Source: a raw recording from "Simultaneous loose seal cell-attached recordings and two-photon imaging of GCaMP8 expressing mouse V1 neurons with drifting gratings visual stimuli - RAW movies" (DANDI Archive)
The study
Layer 2/3 neurons of mouse primary visual cortex were made to express calcium sensors by AAV injection (synapsin promoter). Lightly anaesthetised mice were imaged by two-photon microscopy while a loose-seal pipette recorded one neuron's action potentials. The collection was made to test how quickly and reliably sensor fluorescence reports action potentials.

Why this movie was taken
It is one recording of many, not chosen for its content. The sensor is jGCaMP8m, which brightens as calcium rises with firing, in cell bodies and neuropil about 113 µm deep. The recorded cell, a putative interneuron, lies about 31% from the left and 48% from the top of each panel. Top: fluorescence, fixed contrast. Bottom: dF/F of the same field against each pixel's 25th percentile in this clip, black -13.3% to white +129.2%, dim pixels damped. Full-field gratings drifted at 1.8-3.8 s (270 deg), 5.9-7.9 (45), 9.9-11.9 (315), 14.0-16.0 (225), 18.1-20.1 (360), 22.1-24.1 (315), 26.2-28.2 (90) and 30.3-32.3 (360). The clip covers 0-32.8 s in 198 frames, each averaging 20 raw frames acquired at 120 Hz (about 0.17 s), so faster changes are blurred. Both panels are smoothed; motion and bleaching are uncorrected. Pixels 0.42 µm.

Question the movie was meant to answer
Does fluorescence in the recorded cell and its surroundings change over time, and how does any change relate to the gratings and the cell's action potentials?

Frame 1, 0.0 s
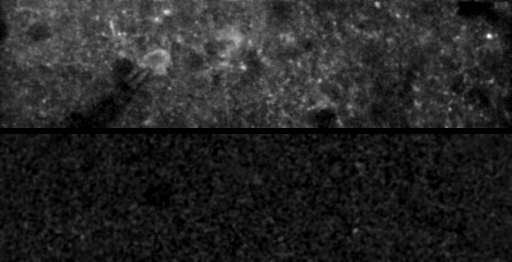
The movie shows a patch of layer 2/3 of mouse visual cortex. The recorded neuron appears as a bright cytoplasmic ring around a dimmer nucleus, the pattern expected when jGCaMP8m is largely kept out of the nucleus. The dark streak reaching its lower-left flank is probably the loose-seal pipette. Around it lies neuropil, a felt of axons, dendrites and boutons with bright puncta, and the dark round gaps are probably unlabelled somata or vessels.

When a neuron fires, voltage-gated channels admit calcium, which binds the sensor's calmodulin domain and brightens its GFP; pumps and buffers then clear it. In mouse visual cortex, parvalbumin interneurons are broadly tuned because they pool input from many differently tuned neighbours, and VIP interneurons are broadly tuned too (PMC4460767), so this putative interneuron might respond to several gratings. The spikes are not drawn in the movie, but the pipette recorded their times.

No grating has drifted yet, and the field is quiet: dF/F is near baseline almost everywhere, with only faint isolated specks. The recorded soma is darker still, about 10% below its own 25th percentile, so its calcium is lower now than during most of the clip. The pipette detects no spikes, so this is probably the cell's true resting level, reached after a period without firing.

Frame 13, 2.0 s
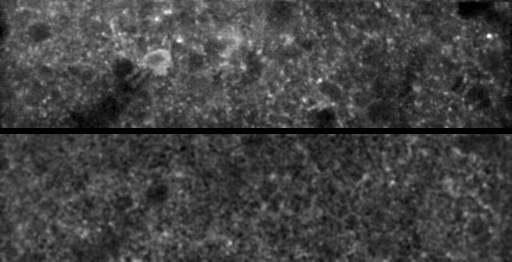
The cortex has gone from sparse spontaneous activity to a network-wide response as the 270 deg grating begins at 1.8 s. Before onset, calcium rose only in isolated neuropil pieces: a short process right of the recorded cell flashed at 0.3 s and mostly faded by 0.7 s, another spot lit at 1.3 s, and a thin neurite at lower left glowed weakly for about a second. These are probably spontaneously active axon or dendrite segments.

By 2.0 s, neuropil across the field has brightened by about 22%, plausibly as visual input drives many boutons and dendrites at once. Stray screen light is a less likely cause: it would add at the instant of onset, yet the neuropil is still at baseline at 1.8 s and rises about 0.2 s later, a delay that fits transmission from retina to cortex.

The recorded neuron joins at once: the pipette detects its first spikes at 1.9 s. Its ring rises by about as much as the neuropil, and looks dark in dF/F only because it started from a lower resting level. Neuropil light could explain a rise of this size, so the firing is known from the pipette rather than from the fluorescence.

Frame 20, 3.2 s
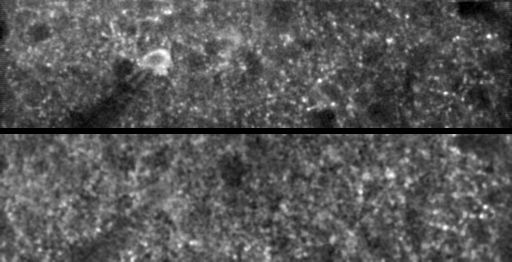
The local network gives a strong onset response that then subsides, although the grating is still drifting. Calcium in the neuropil climbs from 2.0 s to a peak of about 60% near 2.7 s and falls to about 40% by 3.2 s. Members of this sensor family decay fast (jGCaMP8f in boutons halves in about 0.04-0.12 s, PMC12045362), so this decline probably reflects reduced activity, perhaps through synaptic depression, adaptation or recruited inhibition. Uneven drive as the bars drift past could do the same.

The fade is uneven: diffuse neuropil on the pipette side dims most, while puncta in short rows at the far right stay bright, probably boutons along axons that are still firing.

The recorded neuron fires strongly with the network, at tens of spikes per second by the pipette record. Its cytoplasmic ring overtakes the neuropil, peaks near 70% at 2.7 s together with it, and is still about 48% at 3.2 s. From its low resting level that is a rise of nearly 80 points, more than neuropil contamination would give. The nucleus trails the ring throughout. A hazy patch to its right stays dark in dF/F, perhaps an out-of-focus soma that this grating does not drive.

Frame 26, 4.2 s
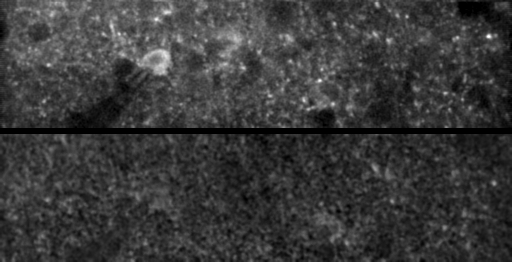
The local network's activity rises and falls in pulses, then drops to roughly a third of its peak around the end of the grating. Neuropil calcium rebounds from its 3.2 s dip to a second, small peak at 3.3-3.5 s, so simple adaptation or depression cannot alone explain that dip. Fluctuating drive or rhythmic excitation and inhibition fits better; the pulses come about 0.7 s apart, faster than the 1 Hz passage of the bars. The collapse is visible in the 3.7 s frame, mostly before the nominal 3.8 s offset, so loss of the stimulus probably did not start it.

At 4.0 s the neuropil briefly brightens again, from about 19% to 33%, perhaps an offset response or another network pulse. A soma-sized patch beside the dark gap at lower right flashes with it and fades by 4.2 s, probably a neuron firing a short burst.

The recorded soma rises above the neuropil during the second peak, joins the 4.0 s pulse and stays above its surroundings at 4.2 s. The pipette shows that it fired until 4.0 s and then stopped, so what remains at 4.2 s is calcium being cleared.

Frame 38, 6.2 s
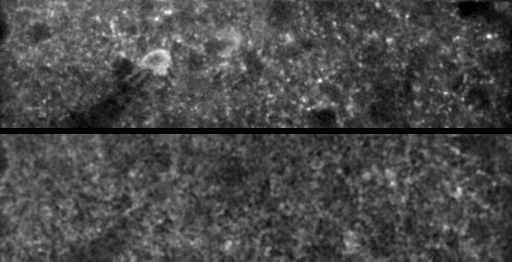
The cortex goes silent between gratings, then responds again as a network to the 45 deg grating that starts at 5.9 s. Neuropil calcium reaches baseline by about 4.8 s and stays there through 5.8 s, broken mainly by two small spots right of the recorded cell at 5.2 s that are gone by 5.5 s, probably spontaneous activity in single boutons or dendritic segments. By 6.2 s neuropil has brightened across the whole field, so a change of 135 deg in drift direction still recruits it. That is plausible in mouse visual cortex, where neurons with different preferences are intermingled and neuropil pools them.

The recorded soma's excess fades by about 4.8 s while the pipette is silent, so this is clearance. At 6.2 s its cytoplasmic ring brightens to about 32%, hardly more than the surrounding neuropil's 30%. The pipette nevertheless records 12 spikes at 6.0-6.2 s, so a brief burst of this size is nearly hidden in the shared neuropil signal. The hazy patch to its right again stays dark in dF/F, consistent with a cell driven by neither grating so far.

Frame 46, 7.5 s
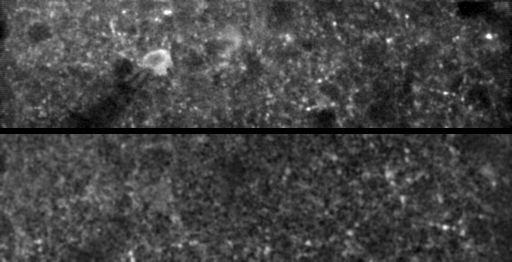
The local network switches off and on again while the 45 deg grating keeps drifting. Neuropil calcium falls by more than half in the single frame step to 6.3 s, is near baseline at 6.5 s, has returned by 6.7 s, is strongest at 7.2-7.3 s, and drops sharply by 7.5 s. Pulses during both gratings suggest synchronous volleys of network firing. These two are about 1.1 s apart, close to the 1 s cycle of the bars, but the pulses under 270 deg were closer together, so up-down state fluctuations under light anaesthesia remain a good alternative.

As diffuse neuropil dims at 7.5 s, short rows of puncta at the far right stay bright, probably boutons on axons still firing or clearing calcium more slowly.

The recorded neuron pauses with the network and resumes with it: the pipette detects no spikes between 6.2 and 6.6 s, then 34 at 6.6-7.4 s. Its ring builds to about 60% at 7.3 s against 40% in the neuropil, and stays above its dimmed surroundings at 7.5 s, just after the last spike. That is a solid response to a second direction, fitting a broadly tuned interneuron. The hazy patch to its right remains dark in dF/F.

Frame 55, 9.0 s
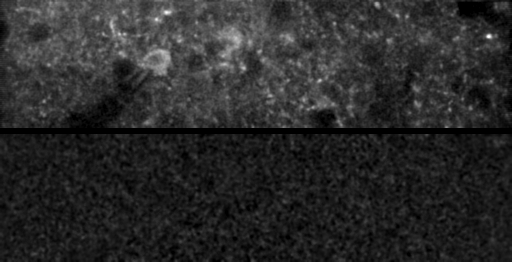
The local network shuts down around the end of the 45 deg grating and stays quiet through the blank screen. Neuropil calcium has already dropped steeply at 7.7 s, just before the nominal 7.9 s offset, and is near baseline by 8.0 s. As with the first grating, the fall begins before the stimulus ends, so it probably starts as the close of a network volley, with loss of visual drive then preventing another.

The far-right puncta outlast the diffuse neuropil, remaining visible at 7.7 s and barely at 8.0 s, consistent with late firing or slower clearance in those boutons. At 8.3 s two isolated spots flash, one on a process above and left of the recorded cell and one to its right. Both nearly vanish by 8.5 s, probably spontaneous activity in single boutons or dendritic segments.

The recorded soma's slight excess persists at 7.7 s and then fades, so it shows no sign of sustained firing. Its cytoplasmic ring is dimmer by 9.0 s, matching the quiet network.

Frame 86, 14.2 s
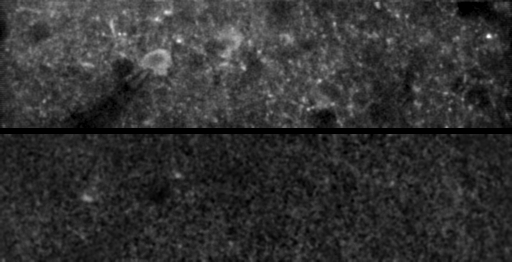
The local network stays quiet until the 315 deg grating starts at 9.9 s, then gives its weakest whole-field response so far, in two pulses. Just before onset, at 9.8 s, only a small spot to the right of the recorded cell lights, probably spontaneous activity. By 10.7 s neuropil calcium is up by about 20%, along with beaded, axon-like processes at far right and a soma-sized patch at the upper edge, probably a neuron firing to this grating. It falls to about 3% by 11.2 s, rises again to about 13% at 11.5-11.8 s, and is back at baseline by 12.3 s.

The recorded neuron fires with both pulses: the pipette records 18 spikes at 10.1-10.6 s and 8 at 11.4-12.1 s. Its ring rises by about 30 points in the first pulse, somewhat more than the neuropil, but barely exceeds it in the second, so eight spread-out spikes leave no distinct mark.

The soma then sinks through the blank and is about 10% below baseline by 14.0 s. At 14.2 s, just after the 225 deg grating begins, two spots flank the cell and neuropil rises faintly, mainly on the right. The soma looks dark in dF/F because it starts from this low level, which predates the grating and so gives no evidence of inhibition; it has already begun to rise and to spike.

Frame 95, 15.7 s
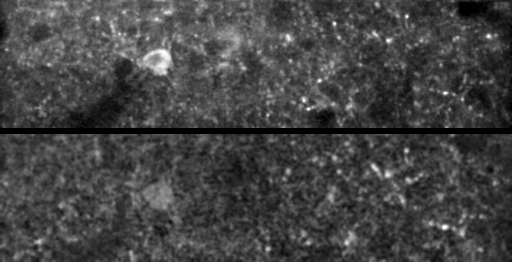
The 225 deg grating evokes strong network activity and the clearest response yet from the recorded neuron. Neuropil calcium jumps across the field between 14.2 and 14.3 s, and the soma jumps in the same frame, by about 50 points against 43 in the neuropil once its lower starting level is counted. By 14.7 s its cytoplasmic ring is very bright, and nearby processes that look like its proximal dendrites rise too. The pipette shows firing from 14.2 to 15.5 s, 87 spikes or about 67 per second, so spikes propagating back into the dendrites are a likely cause, although synaptic calcium entry could contribute.

In dF/F, the rise is first strongest around the rim; by 15.2-15.7 s the whole soma is nearly uniform. Calcium may be equilibrating into the nucleus while the cytoplasm clears, though out-of-focus cytoplasm also contributes there.

By 15.7 s diffuse neuropil has fallen steeply to about 24%, again before the grating ends, but the soma is still near 55% and far-right puncta stay raised. Contamination cannot easily explain the soma's excess; since its last spike came at 15.5 s, the cell is clearing calcium. The hazy patch beside it remains comparatively unresponsive.

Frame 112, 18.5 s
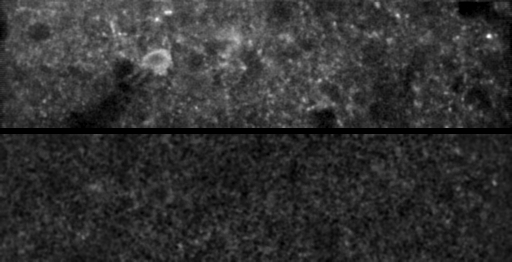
The network shuts down as the 225 deg grating ends, rests through the blank, and is only beginning to respond to the 360 deg grating. Neuropil calcium is near baseline by 16.2 s, while the recorded soma keeps a faint, nearly uniform dF/F excess that is about 9% at 16.3-16.5 s and gone by about 17 s. The pipette detects no spikes after 15.5 s, so this tail is clearance after an intense burst, not late firing. The sensor itself may add to it: jGCaMP8f decays more slowly after many spikes than after one (PMC12045362), and jGCaMP8m may too.

During the blank only small pieces light up: two aligned spots in the upper right neuropil at 17.0 s, probably one process, then single spots elsewhere at 17.5 and 18.0 s. Each is brief, as expected for spontaneous activity in individual axons or dendrites.

At 18.5 s, 0.4 s after onset, neuropil rises weakly across the field, by about 8%. This is probably the start of a volley, or a weaker response to this direction. The soma's ring has risen slightly more, by about 13 points from its resting level, and the pipette shows it has been spiking since 18.2 s, so it is among the first cells recruited.

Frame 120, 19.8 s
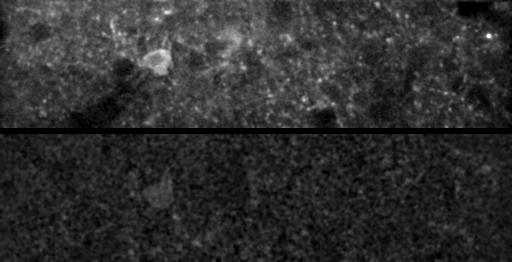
The 360 deg grating drives a full network volley and clear activity in the recorded neuron, so the weak rise at 18.5 s was a volley starting, not a weak response to this direction. By 18.6 s calcium has jumped across the neuropil, and the soma's rim rises with it around a darker centre. The nucleus gains on the rim by 19.0 s and matches it by 19.8 s. This repeats the rim-first pattern seen with the 225 deg grating, and because out-of-focus cytoplasm should brighten along with the rim, the delay favours calcium spreading into the nucleus, where some sensor may be present.

The neuropil peaks at 18.8 s, dips at 19.1 s, partly rebounds at 19.5 s and is near baseline by 19.8 s, again before the grating ends. The soma follows both pulses, then dims more slowly and stays above its surroundings together with a short process at its upper edge, probably a proximal dendrite. The pipette records 50 spikes from 18.2 to 19.5 s and none in the last 0.3 s, so at 19.8 s the cell is clearing calcium. Strong responses to 225 and 360 deg fit broad tuning.

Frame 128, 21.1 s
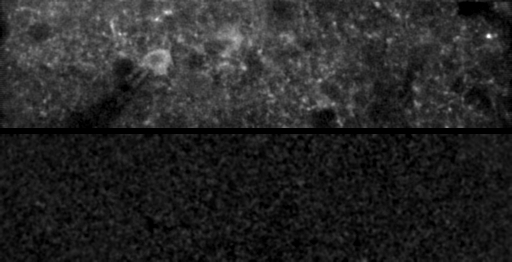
The network gives one more small pulse as the 360 deg grating ends, and the recorded neuron then finishes clearing its calcium. Neuropil calcium climbs from about 5% at 19.8 s to about 13% at 20.1 s and is gone by 20.5 s. The rise begins just before the nominal 20.1 s offset, so a third network pulse is at least as likely as an offset response. The recorded neuron takes part with two spikes at 20.0 s, which interrupt its decay: the soma holds near 17-19% from 20.0 to 20.1 s instead of falling. Two spikes therefore barely show against the tail of the earlier burst.

The short process at its upper edge, probably a proximal dendrite, is no longer distinct by 20.0 s, whereas the soma keeps a faint dF/F excess until about 20.8 s. A thin dendrite has more membrane and pumps per unit volume, so it would be expected to clear calcium faster than the cell body. The lingering somatic excess is nearly uniform, which fits slow clearance from the nucleus as well as the cytoplasm, though out-of-focus light could blur that distinction.

The cytoplasmic ring still visible at 21.1 s is the sensor's resting fluorescence.

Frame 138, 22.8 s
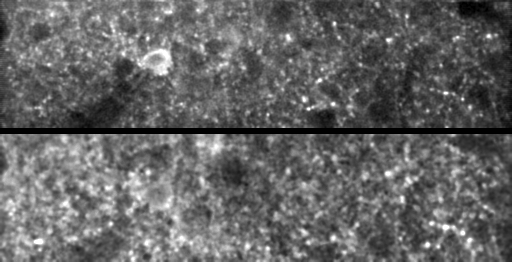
The cortex goes from spontaneous firing in single fibres to a network volley as the 315 deg grating begins at 22.1 s. During the blank, the same short process right of the recorded cell that flashed at 0.3 s lights at 21.5 s, is brightest at 21.8 s and is indistinct by 22.3 s. Its growing signal suggests repeated spikes or local calcium entry in one dendrite or axon, while a thin neurite at lower left glows only weakly.

At 22.3 s calcium rises faintly across the neuropil with a few brighter foci; by 22.5 s the rise is general, and it is stronger still at 22.8 s. Beaded far-right axons join in, as they did to this direction at 10.7 s.

The recorded neuron starts with the network, not after it: the pipette detects spikes from 22.3 s, and the soma rises as much as the neuropil in that frame, looking dark only because it began below its own baseline. By 22.8 s its ring has reached about 76% against 57% in the neuropil, with the nucleus trailing at about 54%, so contamination alone no longer explains it. The hazy patch to its right stays unresponsive.

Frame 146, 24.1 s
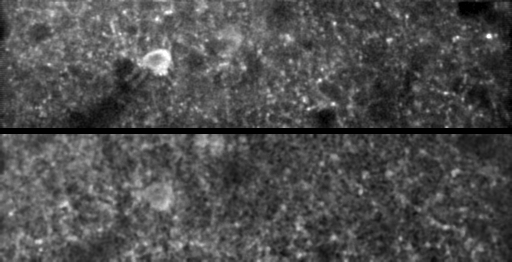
The recorded neuron shows a response to 315 deg that neuropil contamination cannot easily explain. Neuropil calcium drops sharply by 23.0 s, rebounds in a second volley at 23.5 s, then eases to about 36% at 24.0-24.1 s, still clearly raised when the grating ends. The soma rises with the rebound to about 73%, then stands well above its surroundings at 24.0-24.1 s, still near 65%. The pipette detects spikes until 24.1 s, so the soma's plateau is sustained firing through and after the volleys, not slow clearance alone. With 76 spikes since 22.3 s, this response is far larger than the 26 spikes of the first 315 deg presentation, so direction alone does not set this neuron's output.

The beaded far-right axons stay bright through the dip, strengthen at 23.5 s and fade by 24.0 s, so their boutons probably keep firing between volleys. The soma-sized patch at the upper edge, active during the first 315 deg grating, lights again and outlasts the neuropil. That repeat suggests a neuron reliably driven by this direction, while the hazy patch below it remains unresponsive.

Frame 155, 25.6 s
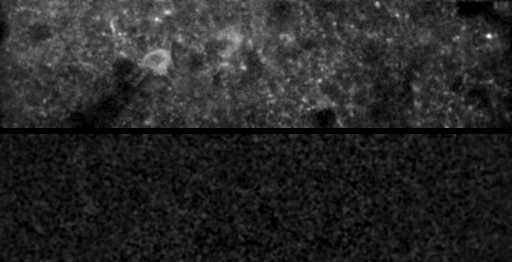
The network and then the recorded neuron return to rest after the 315 deg grating, the soma lagging by a few tenths of a second. Neuropil calcium roughly halves between 24.1 and 24.3 s, so this final decline coincides with the nominal offset, and it is near baseline by 25.0 s.

The recorded soma keeps a nearly uniform excess that shrinks steadily, is barely visible at 25.1 s and is gone by about 25.5 s. The pipette detects no spikes after 24.1 s, so this smooth fade is clearance. The active neuron at the upper edge is indistinct by 24.6 s, so slow decay is not shared by every soma. The recorded cell may have held a larger calcium load, or may carry strong calcium buffers: parvalbumin, in fast-spiking interneurons, is itself a calcium-binding protein (PMC9597886).

One spot at far lower right flashes at 24.6 s, probably spontaneous activity in a single bouton or dendritic segment; otherwise the blank is quiet.

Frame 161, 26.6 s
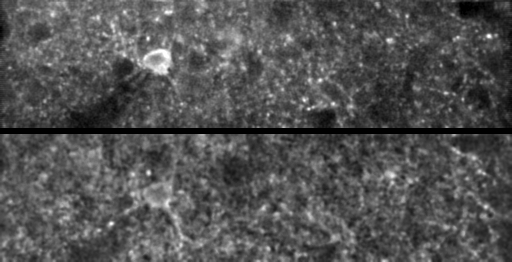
The 90 deg grating, which starts at 26.2 s, drives both the network and the recorded neuron, and its dendrites now stand out more clearly than before. The blank is quiet except for a short process near the upper edge that flashes at 25.8 s, probably spontaneously. Neuropil calcium is still close to baseline at 26.3 s, then jumps across the field by 26.5 s.

The soma's rim rises in that same frame and already exceeds the neuropil, by about 41% against 26%, and the pipette detects spikes from 26.3 s, so the cell fires from the start of the volley, as it did with the earlier gratings. By 26.6 s its centre has begun to fill in, repeating the rim-first pattern. A dendrite running from its lower right edge becomes bright, with thinner processes to the lower left and above. In basket cells of visual cortex, back-propagating spikes raise dendritic calcium actively but less and less with distance from the soma (PMC11872923), which fits bright proximal branches, although synaptic entry may add to it.

Beaded far-right axons light as they did to 315 deg, so they are not selective for that direction. The hazy patch stays unresponsive.

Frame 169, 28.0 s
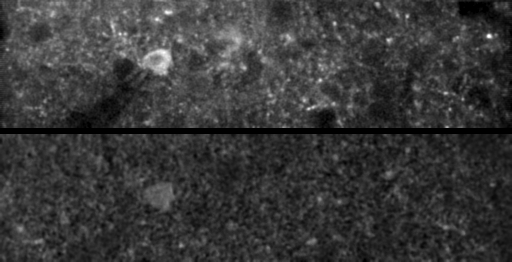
The recorded neuron sustains a response to 90 deg as strong as the one to 225 deg, then clears calcium after its firing stops. At 26.8 s neuropil, soma rim and dendrites brighten together. By 27.1 s the dendrites have largely sunk into the neuropil, yet the soma stays bright and nearly uniform through 27.5 s. The pipette records 72 spikes from 26.3 to 27.5 s, about 60 per second, so the somatic plateau is maintained by continued firing. Thin branches should clear quickly, so their early peak may mean that the burst was densest at its start. The lower-right dendrite faintly re-emerges at 27.5 s, as the last spikes arrive and the neuropil dims.

Neuropil activity lasts about a second without the deep dip seen during earlier gratings, then collapses by 27.8 s, before the 28.2 s offset. The soma dims too but keeps a uniform excess at 28.0 s, about 37% against 14%, with no spikes since 27.5 s, so this is clearance; a few far-right puncta persist weakly.

A soma-sized patch above the dark gap at lower right, probably the cell that flashed at 4.0 s, lights at 26.8-27.1 s and fades by 27.3 s, suggesting a brief burst.

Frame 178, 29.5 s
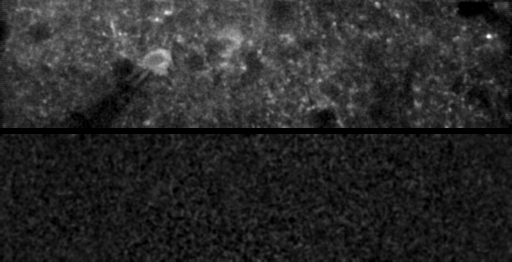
The network makes one more small pulse and then returns to rest after the 90 deg grating, again with the soma last. Neuropil calcium, about 12% at 27.8 s, climbs to about 18% at 28.1 s and is near baseline by 28.5-28.6 s. This rise starts before the nominal 28.2 s offset, so it is more likely another weak network pulse than a response to the grating's end. At 28.3 s a short, irregular process in the right-hand neuropil stands out and then fades over about 0.3 s, probably a dendrite or axon firing late or at stimulus offset.

The recorded neuron does not fire with this pulse: the pipette is silent after 27.5 s, and the soma decays straight through it. The soma therefore nearly merges with the neuropil at 28.3 s and reappears as a faint, uniform excess at 28.5-28.6 s only because the neuropil drops away beneath it. The excess is barely detectable at 29.0 s and gone by 29.3 s. This long tail fits slow clearance of a large calcium load after a strong response.

One spot at lower right flashes at 29.0 s, probably spontaneous activity; the blank is otherwise quiet through 29.5 s.

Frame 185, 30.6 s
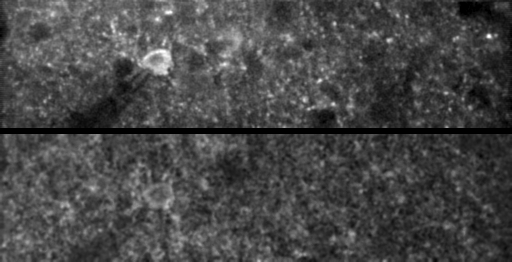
The network is quiet in the blank, then responds sooner to the second 360 deg grating (onset 30.3 s) than to the first. One spot right of the recorded cell lights at 29.6-29.8 s and another, far to its left, at 30.3 s. Both are probably spontaneous activity in single boutons or dendritic segments.

By 30.5 s, about 0.2 s after onset, calcium is up by about 25% across the neuropil; at 18.5 s, 0.4 s after the first onset, the rise was still weak. With direction unchanged, the network's state or the bars' starting phase may set the delay. The recorded cell itself spiked about 0.1 s after both onsets, so early input reached it each time and only the wider volley was delayed.

The recorded soma rises with the network: at 30.5 s its ring is up by about as much as the neuropil, and by 30.6 s it reaches about 50% against 30%, exceeding a dimmer centre, while short processes beside it brighten. The bright line on its right edge may be exaggerated by slight movement. The rise repeats the rim-first pattern with firing from 30.4 s. Neuropil on the cell's side is still climbing while the right-hand neuropil has levelled off. The hazy patch stays unresponsive.

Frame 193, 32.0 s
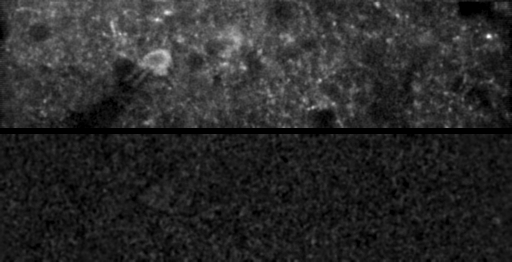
The network fires a second, stronger volley and then falls silent while the 360 deg grating is still drifting. Neuropil calcium dips at 30.8 s, surges by 31.1 s, especially on the recorded cell's side, and is near baseline by 31.6-31.8 s, well before the 32.3 s offset. The first 360 deg grating also gave two main pulses, but each came about 0.4-0.5 s later after onset. Earlier arrival of the bars or a quicker network trigger could shift both pulses together.

During the dip, a thin process right of the recorded cell, a spot at its far end and another short process farther right flash alone, so these fibres are probably firing out of step with the network.

The recorded soma stays raised through the dip and brightens with the second volley to about 65%, alongside nearby processes. The pipette records 39 spikes from 30.4 to 31.1 s and then none as the volley ends. The soma's excess becomes nearly uniform and fades smoothly, barely detectable by 32.0 s. Its silence during the last second of the grating shows that its firing follows network volleys rather than the grating's mere presence.

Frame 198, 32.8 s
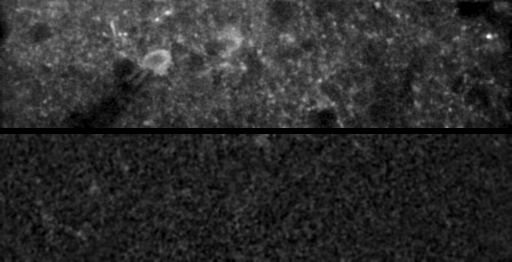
The local network gives one weak, brief pulse as the 360 deg grating ends, then returns to rest with only scattered fibres active. At 32.3 s calcium rises by about 11% across the neuropil, along with the soma-sized patch at the upper edge that responded to 315 deg and a thin oblique process at far right. Most of this is gone by 32.5 s. It resembles the small pulses near the ends of the 270, first 360 and 90 deg gratings and could be an offset response, but a small spontaneous volley could also explain it.

The recorded neuron takes part minimally: the pipette detects two spikes at 32.3 s, while its ring rises from about 8% to 14%, less than the neuropil and hard to see in dF/F. A couple of spikes can thus be lost in the shared background. A thin line along its right edge from 32.1 to 32.6 s more likely reflects slight movement than dendritic activity.

A spot left of the cell at 32.5-32.6 s and a weakly glowing neurite at lower left by 32.8 s are probably spontaneous activity, returning the tissue to its pre-stimulus pattern.

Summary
In this patch of visual cortex, visual input drives synapses and local neurons together. Spikes admit calcium, which jGCaMP8m reports. Neuropil calcium rises during all eight gratings, least to the first 315 deg (about 20%) and most to 270 and 225 deg (about 60%), and rests between them, apart from brief, probably spontaneous flashes in single fibres. Responses come in pulses, with dips near 3.2, 6.5, 11.2, 19.1, 23.0 and 30.8 s. They often fall before the grating ends, and small extra pulses follow near 4.0, 20.1, 28.1 and 32.3 s.

The recorded neuron fires with these volleys and starts with them; it looks late in dF/F only when it begins from a low resting level. Its strongest somatic signals, to 225 deg (14.7-15.5 s) and 90 deg (26.8-27.5 s), are similar in size, and 270 deg is close behind near 2.7 s. Dendrites light early at 26.6 s. After the last spikes the soma fades smoothly, for up to about a second longer than the neuropil, and is near rest at 32.8 s.

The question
Yes, fluorescence changes with the gratings in both the surroundings and the recorded cell, and the change follows the cell's action potentials. The pipette counted 84 spikes around the 270 deg grating, 46 for 45 deg, 26 for the first 315 deg, 87 for 225 deg, 52 for 360 deg, 76 for the second 315 deg, 72 for 90 deg and 41 for the second 360 deg. Summed somatic fluorescence tracks these counts closely (r = 0.98 over eight gratings), and somatic signal outlasting the last spike is clearance. The neuropil tracks them just as well (r = 0.99), so the cell's firing mirrors network activity, and part of the somatic signal could be contamination; the soma's excess over neuropil still correlates (r = 0.82). Fluorescence misses small events: 12 spikes at 6.2 s and two each at 20.0 and 32.3 s barely stand out. Each frame averages 0.17 s, so single spikes are not resolved. The cell fires to all six directions shown, which suggests broad tuning, but 26 against 76 spikes to the same 315 deg shows that repeats are too few to establish it.

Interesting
1. Network activity pulses within gratings and often collapses before offset, and the recorded cell pauses with it (no spikes at 6.2-6.6 s or 31.1-32.3 s). Pulses come about 0.5-1.3 s apart, often faster than the 1 Hz bars, so passing bars alone are unlikely to pace them; recruited inhibition or anaesthetic state could. I am confident of the pulses but not of their cause. Varying temporal frequency while recording the local field potential, then repeating awake, would separate these.

2. The recorded soma brightens rim-first: the nucleus starts at about 0.7 of the rim's rise and catches up or overtakes as it fades (18.6-20.0 and 26.5-28.0 s). Its resting level also depends on recent firing, about 10% lower at 0-1.8 and 13-14 s than after strong responses. Calcium may spread into the nucleus and clear slowly, strong buffers may prolong the signal, or the sensor may slow with use, as jGCaMP8f does (PMC12045362). I am sure of the sequence and unsure of the mechanism. A nucleus-targeted sensor, with decay compared against spike count, would test it.

3. The neuron fires about three times as much to the second 315 deg grating as to the first, and the second 360 deg volley arrives about 0.4 s sooner although the cell's first spikes come 0.1 s after both onsets. Network state or starting bar phase could set response size and timing. The differences are clear, but two trials each are few. Many phase-controlled repeats with state monitoring would test this.

